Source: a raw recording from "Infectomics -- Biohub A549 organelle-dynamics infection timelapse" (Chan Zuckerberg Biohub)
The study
Live human lung adenocarcinoma A549 cells carrying a fluorescent organelle reporter are imaged over time on Mantis, a correlative label-free and light-sheet microscope, with or without virus. With this marker the archive has 8 uninfected fields (wells B1, B3) and 8 dengue fields (wells B2, C2).

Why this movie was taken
It is one of the dengue fields (MOI 5, well B2), part of a systematic collection on organelle dynamics during infection; it was not chosen for what it shows. Top: fluorescence, green = SEC61B (endoplasmic reticulum). A viral sensor (magenta) is listed, but this well shows only background there, so its cells appear to lack it; no channel reports which cells are infected. Bottom: label-free phase of the same field, one plane. 125 frames, 10 min apart, 4 to 24.67 h after infection (taking the archive's 'hours post perturbation' as the first frame); 0.189 µm per pixel. Fluorescence is a projection that may not span the whole cell depth, shown at fixed contrast with gamma 0.7; the brightest parts can saturate. Bleaching, drift and focus are uncorrected. Fields of one well can overlap.

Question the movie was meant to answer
Do the ER signal, cell shape and cell number change over these hours in a dengue-exposed well, and if so how and when, compared with uninfected fields?

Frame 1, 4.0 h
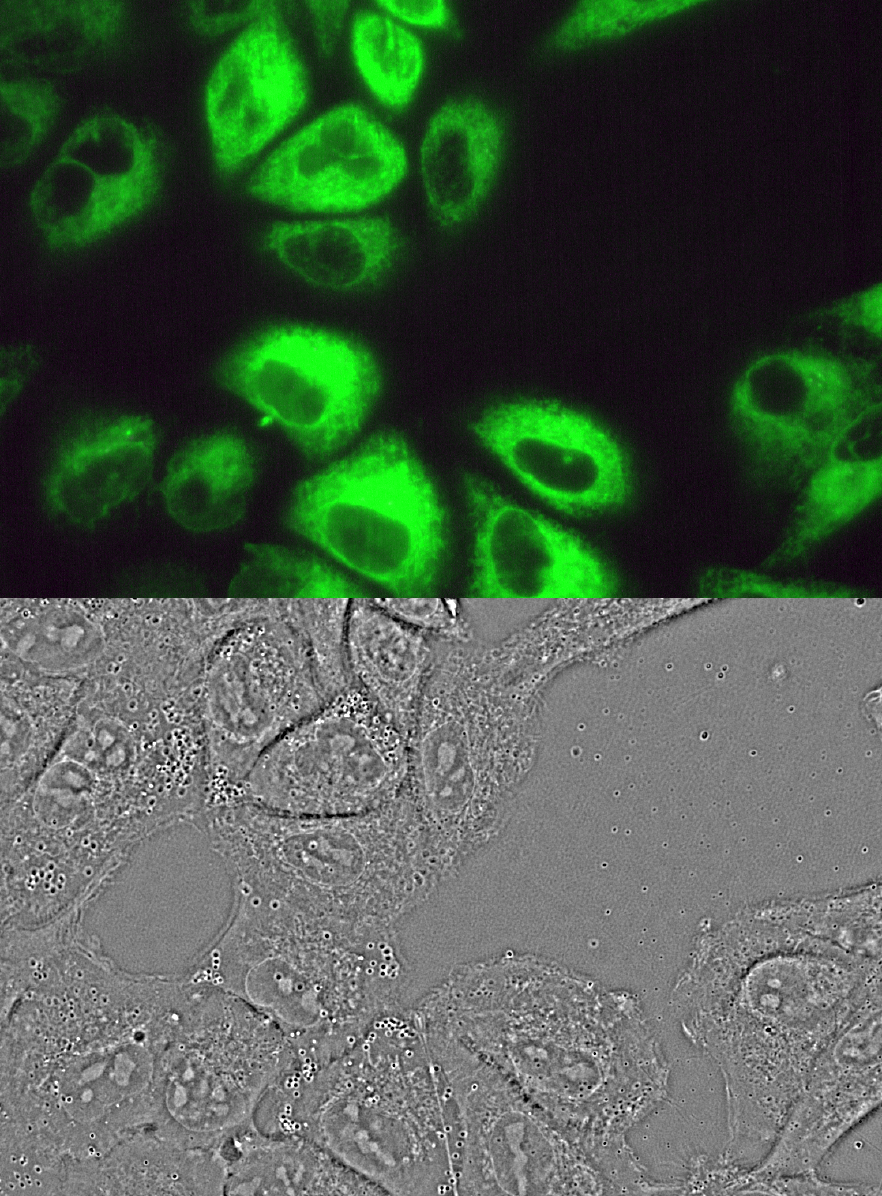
These A549 lung carcinoma cells carry fluorescent SEC61B, a subunit of the channel that threads new proteins into the endoplasmic reticulum (ER), so the signal maps ER membrane continuous with the nuclear envelope. Known dengue biology makes this organelle the target: the virus enters by endocytosis, its RNA is translated at the ER into a membrane-spanning polyprotein, and replication vesicles form by invagination of ER membrane. The movie asks whether that remodelling, or later damage, becomes visible in the ER, cell shape or cell number.

At 4 h the cells look healthy. They are spread and adherent, with intact nuclei, prominent nucleoli and flat lamellae bordering open substrate, and none is clearly rounded or fragmenting. The reporter outlines nuclei and fills a reticular cytoplasm that thins outward; the thin margins seen in phase extend well past the detectable ER. One cell on the left appears binucleate. SEC61B brightness varies severalfold between neighbours, probably from unequal reporter expression. Several cells hold a dense, partly saturated ER mass on one side of the nucleus. Viral output should still be low this early, so I read these masses as baseline organisation rather than replication sites, though uninfected fields must confirm it. Nothing here identifies which cells are infected.

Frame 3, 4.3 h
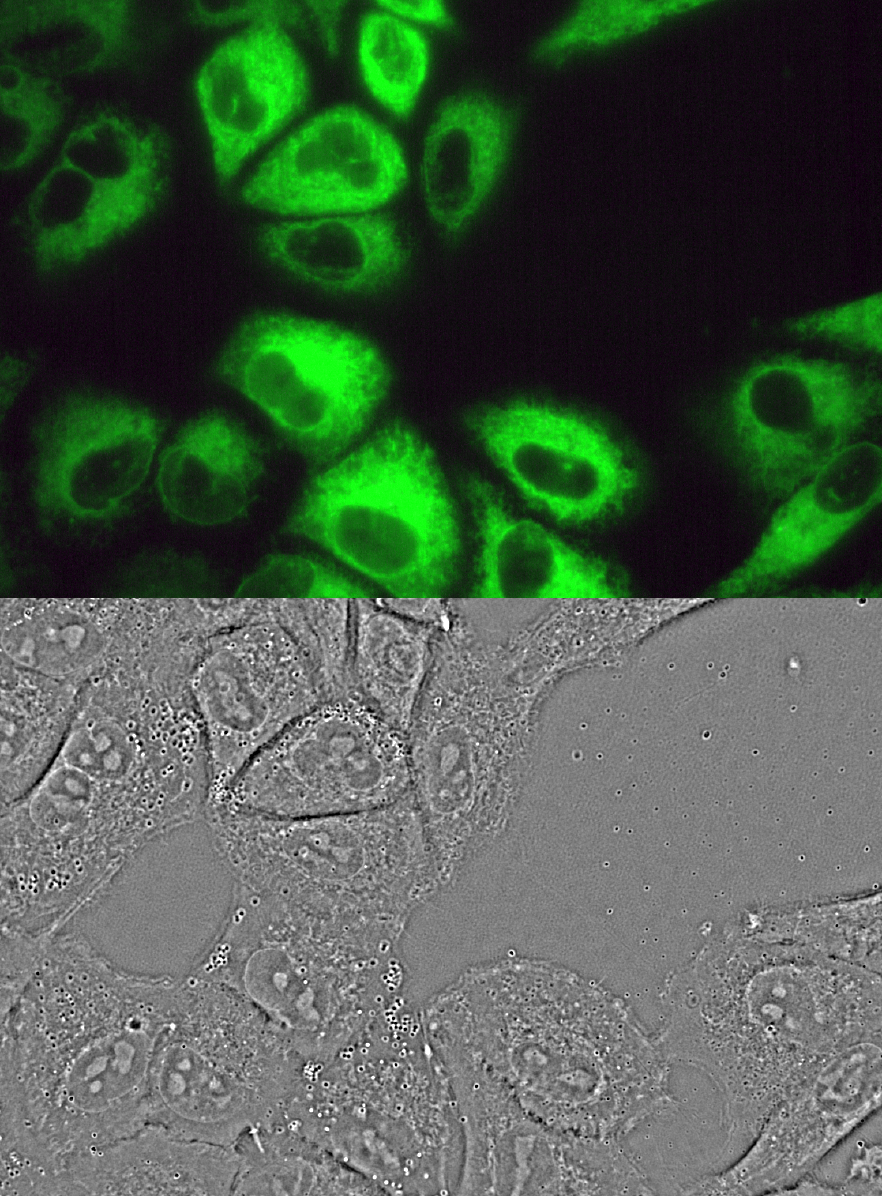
The cells are crawling and remodelling their edges as adherent epithelial cells normally do, with no clear sign of infection over these 20 minutes. The fastest change is in the right-hand group. A spindle-shaped cell slides further into the field, carrying its nucleus and surrounding ER with it, and its neighbour's thin lamella spreads toward the large cell across the gap, narrowing the open substrate between them. Actin-driven protrusion and adhesion turnover probably power this, though neither is labelled.

The ER follows more slowly. Several cells now show a more visible reticular fringe at the ER's outer boundary, consistent with tubules extending along microtubules, but a slight focus change could reveal the same fringe. The dense masses beside nuclei persist in the same cells, which fits a stable baseline feature. Short bright lines within some nuclear outlines are probably envelope folds. Nucleoli remain prominent, and no cell rounds up, divides or dies.

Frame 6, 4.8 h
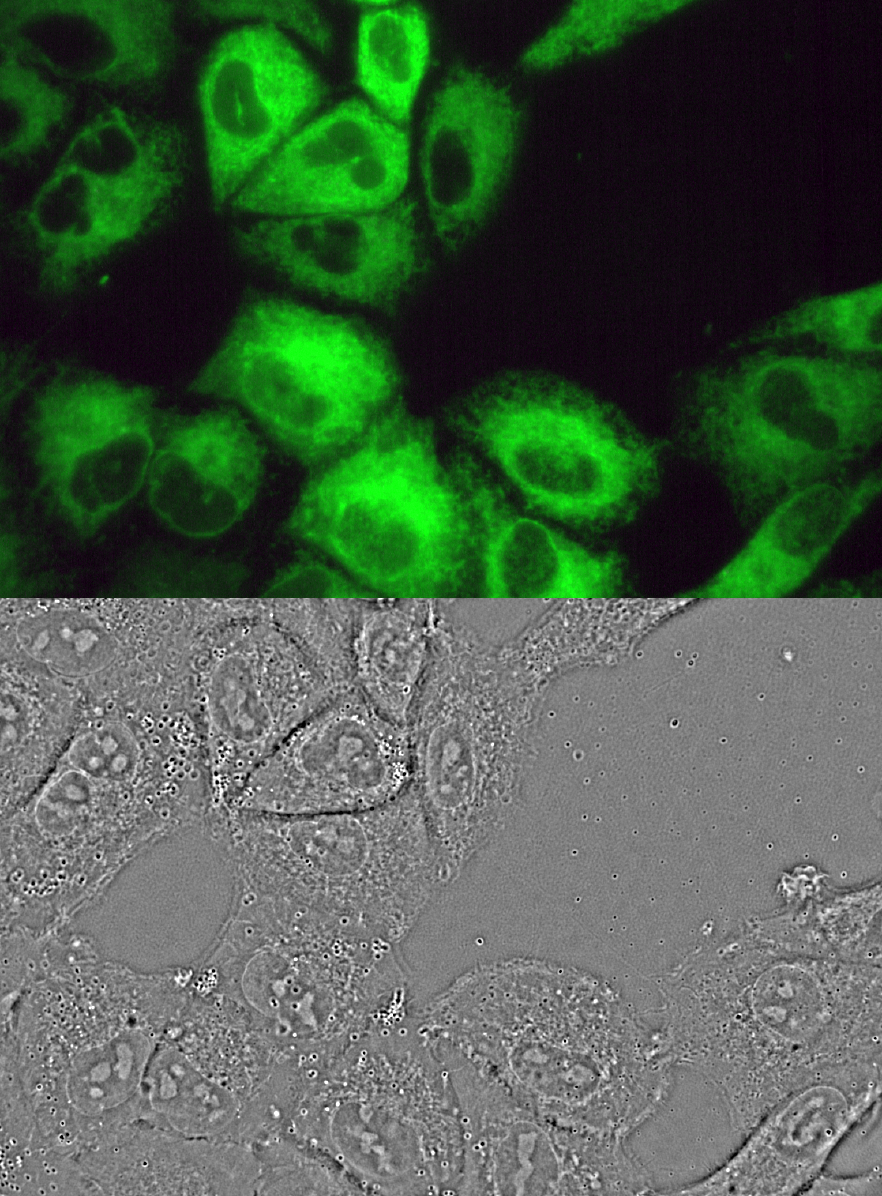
The cells are still migrating and making contact, with no change attributable to dengue. The lower spindle cell on the right keeps advancing steadily, its nucleus and ER moving together, while the spindle cell above it also pushes further in. The neighbour between them has spread enough for its ER fringe to approach that of the large cell, leaving a pocket of bare substrate below their contact.

Across many cells at once, the ER fringe sharpens while ER texture fills in over nuclei and the dense perinuclear masses look softer. That favours an optical plane shifted toward the base of the cells, so it weakens my earlier idea of tubule extension. The lobed nuclear shadow on the right is also suspect, because phase still shows a rounded nucleus.

Refractile granules, possibly lipid droplets or lysosome-related bodies, gather from a scattered string into tight clumps at cell borders. A ruffled clump without detectable SEC61B appears abruptly beside the upper spindle cell; it may be debris or a membrane ruffle. No cell in view divides or clearly dies.

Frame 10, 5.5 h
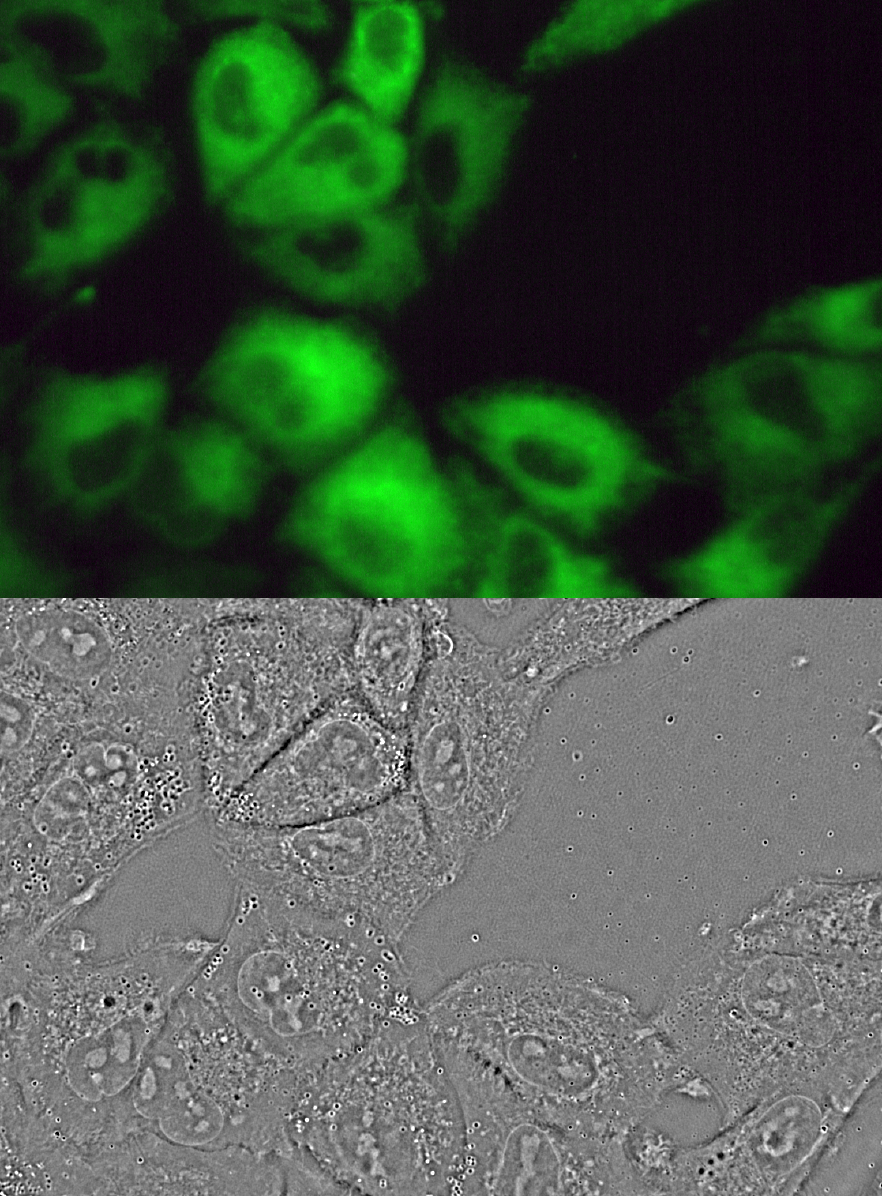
The cells keep crawling and hold a normal adherent shape; nothing yet points to dengue damage. On the right, the lower spindle cell advances further with its nucleus and ER, and the bare pocket between it and its neighbours shrinks as their lamellae spread. No cell rounds up, divides or clearly dies.

The reticular ER persists through 5.3 h, then SEC61B blurs in every cell at once while phase still resolves nucleoli and granules. That is fluorescence defocus rather than ER collapse, so ER texture at 5.5 h cannot be interpreted.

Before the blur, two nuclei, in the bright central cell and in one of the lower-left pair, show clear two-lobed envelopes that phase also supports. Such lobing is common in carcinoma cells and probably predates any viral effect. On the left, a SEC61B-bearing bulb on a thin strand edges along the bare gap, perhaps a slender process or retraction fibre.

The upper spindle cell's clump at 4.8 h was most likely a membrane ruffle: it stood on the cell's own edge, and 10 minutes later a broad thin lamella bulges from the same place, as expected when an actin-driven fold collapses forward. True floating debris also crosses the field, as at 5.2 h.

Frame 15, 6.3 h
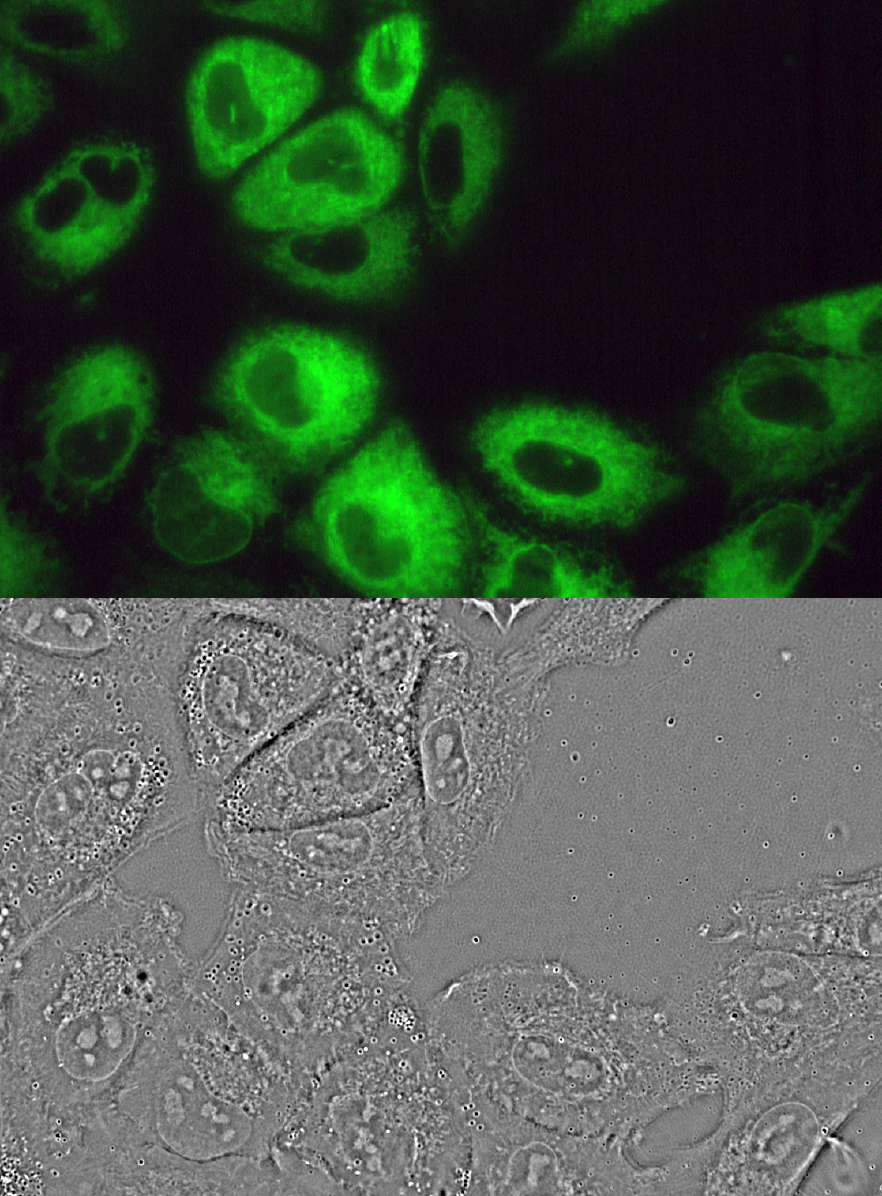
The cells keep reshaping their margins and nuclei, but the ER network stays intact, with nothing specific to dengue. SEC61B resolves reticular ER and nuclear envelopes again by 5.7 h, blurs once at 6.2 h and returns at 6.3 h, confirming that the blur was defocus. Sharper nuclear rims and a more compact ER in several cells could reflect a different focal plane, so I do not read them as ER retraction.

The lobed nuclei in the central cell and the lower-left pair look rounder by 6.3 h, and phase supports this in the lower-left one. The lobing is therefore at least partly changeable, probably shaped by cytoskeletal forces during crawling.

On the left, the SEC61B-bearing bulb breaks into small spots at 6.0 h and fades, consistent with a retracting or fragmenting process, while the lower cell spreads its lamella into the gap. On the right, the bare pocket has stopped shrinking and widens slightly. No cell divides or clearly dies.

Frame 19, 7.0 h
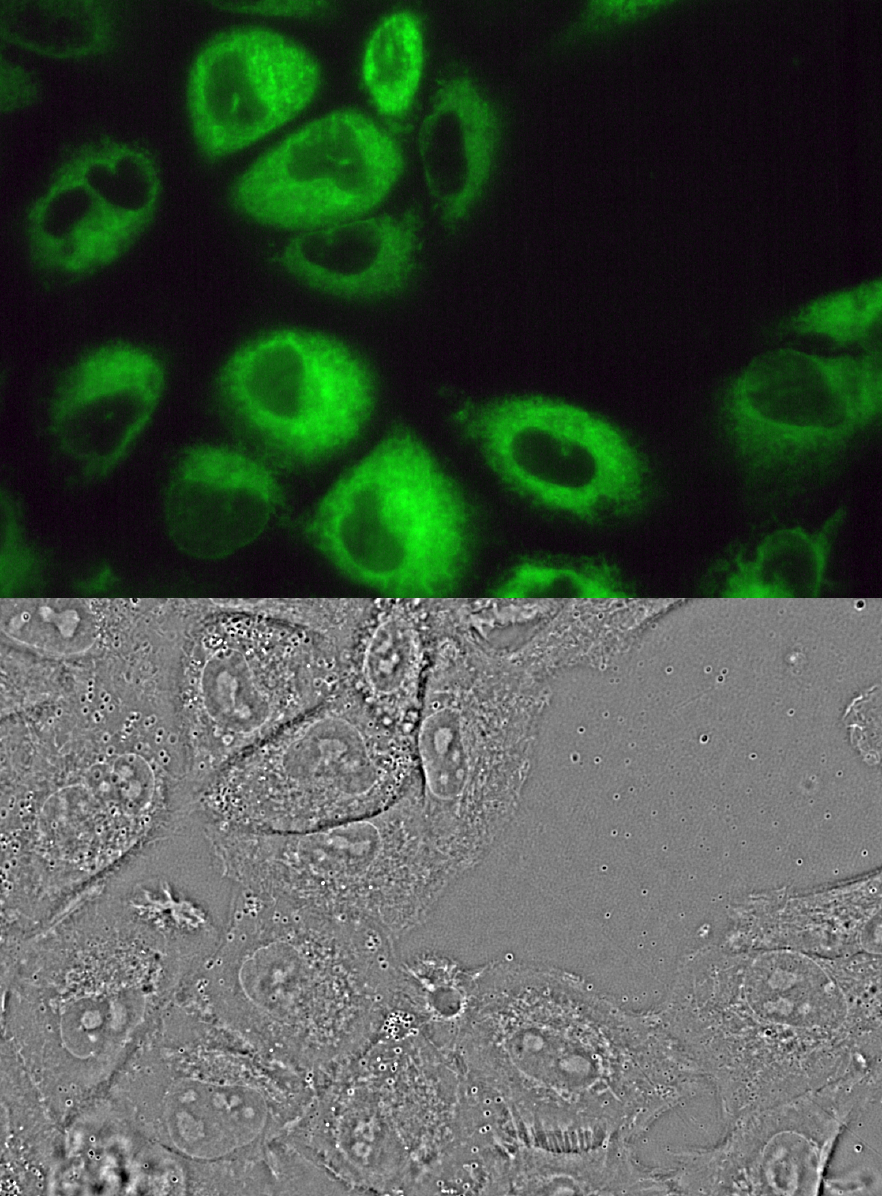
The cells facing open substrate are making vigorous, short-lived membrane ruffles while their bodies barely move. Small curled folds flicker at the left cell's margin beside the bare gap, enlarging into a frilled tuft by 7.0 h. A spiky, ring-like ruffle forms where the elongated right-of-centre cell meets its neighbours. Probable drivers are bursts of actin polymerisation, and the ring, which closes round a pale circular space about 6 µm across, resembles a circular ruffle or macropinocytic cup, though uptake is not shown.

That same cell puts a small SEC61B-bearing patch near the ring while its ER recedes at the opposite end, consistent with modest repolarisation. Its lower neighbour shifts away, and parallel ridges appear at their border, perhaps folds or retraction fibres.

At lower left, an out-of-focus body shifts rapidly between frames, more like something floating than a crawling cell. ER softening across many cells is best read as focus. No cell visibly divides or dies, and uninfected A549 cells can ruffle too, so nothing here points specifically to dengue.

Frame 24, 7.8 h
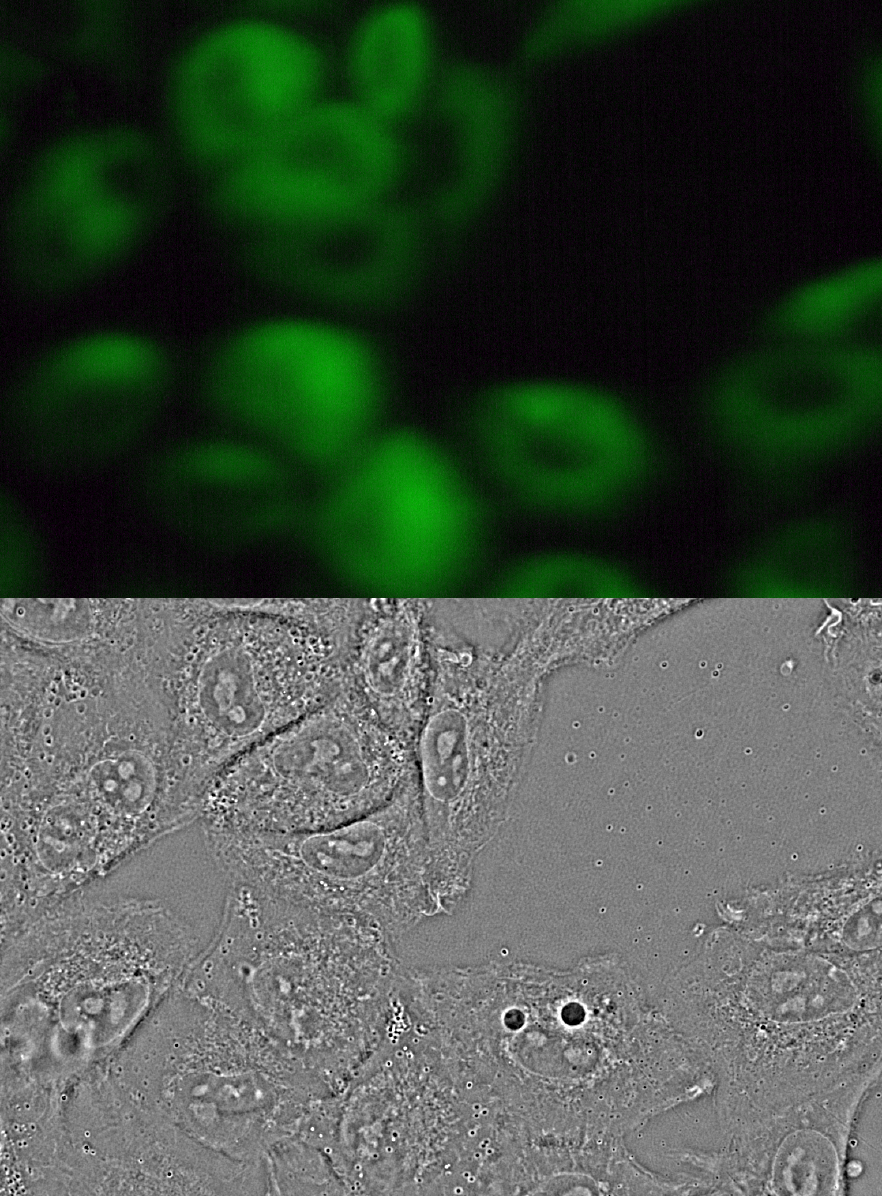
The elongated right-of-centre cell now appears to be engulfing fluid by macropinocytosis. Its ring-like ruffle is gone by 7.2 h, and a round vacuole about 4 µm across lies just inward of that site. A second frilled ruffle appears at 7.7 h beside a new oval vacuole, which becomes round by 7.8 h. Both vacuoles look dark in phase while nucleoli look bright, consistent with dilute fluid, and both exclude SEC61B, so the ER is displaced around them. Uptake, unproven in my last note, is now well supported, though no fluid tracer confirms it.

The first vacuole shrinks slightly but barely moves, perhaps losing water and membrane as it matures. A549 cells carry mutant KRAS, which promotes macropinocytosis in other cancer cells, so this needs no viral cause.

The left cell's tuft is also gone by 7.2 h, while a new ruffling cell edges in at upper right. The unfocused body now overlies the left cell. SEC61B blurring everywhere at 7.8 h is defocus; no division or clear death is visible.

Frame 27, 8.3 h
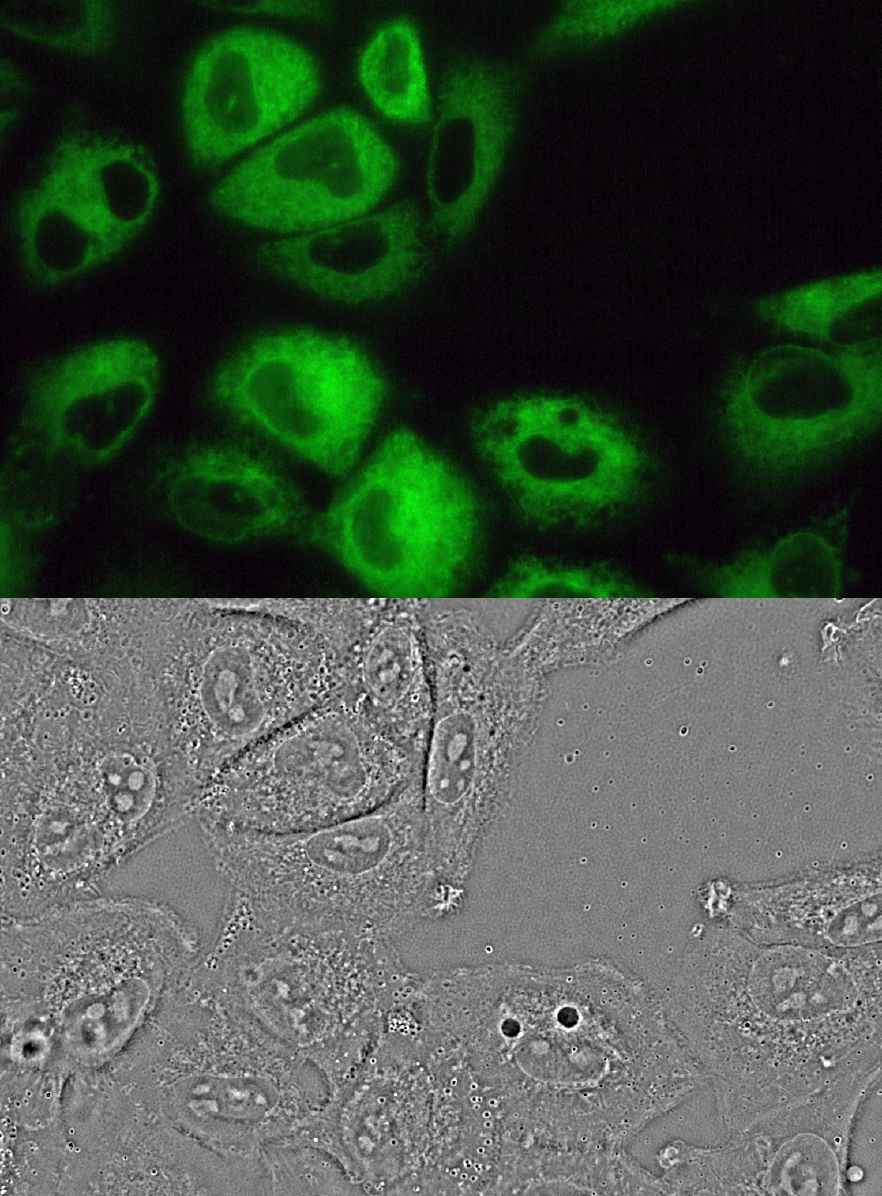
The two macropinocytic vacuoles persist as stable, separate compartments, and the ER has settled around them. With focus recovered at 8.0 h, SEC61B shows two round gaps matching the dark vacuoles in phase. The vacuoles stay beside the nucleus and look slightly smaller, although focus could account for that. They have neither fused nor been expelled in these 30 minutes. The same cell's nuclear envelope is indented on their side, perhaps because vacuoles and nearby perinuclear organelles press on it, but this could predate them.

Ruffling goes on elsewhere. The fold at this cell's far corner is gone by 8.0 h, while frilled tufts stand at 8.3 h on the tip of the cell across the gap and on the upper spindle cell. The first had vanished and regrown within about 20 minutes, as bursts of actin-driven protrusion would.

Reticular ER, nuclear envelopes and the dense perinuclear masses are all preserved, so the 7.8 h blur was indeed defocus. No division, clear death or dengue-specific ER change is visible.

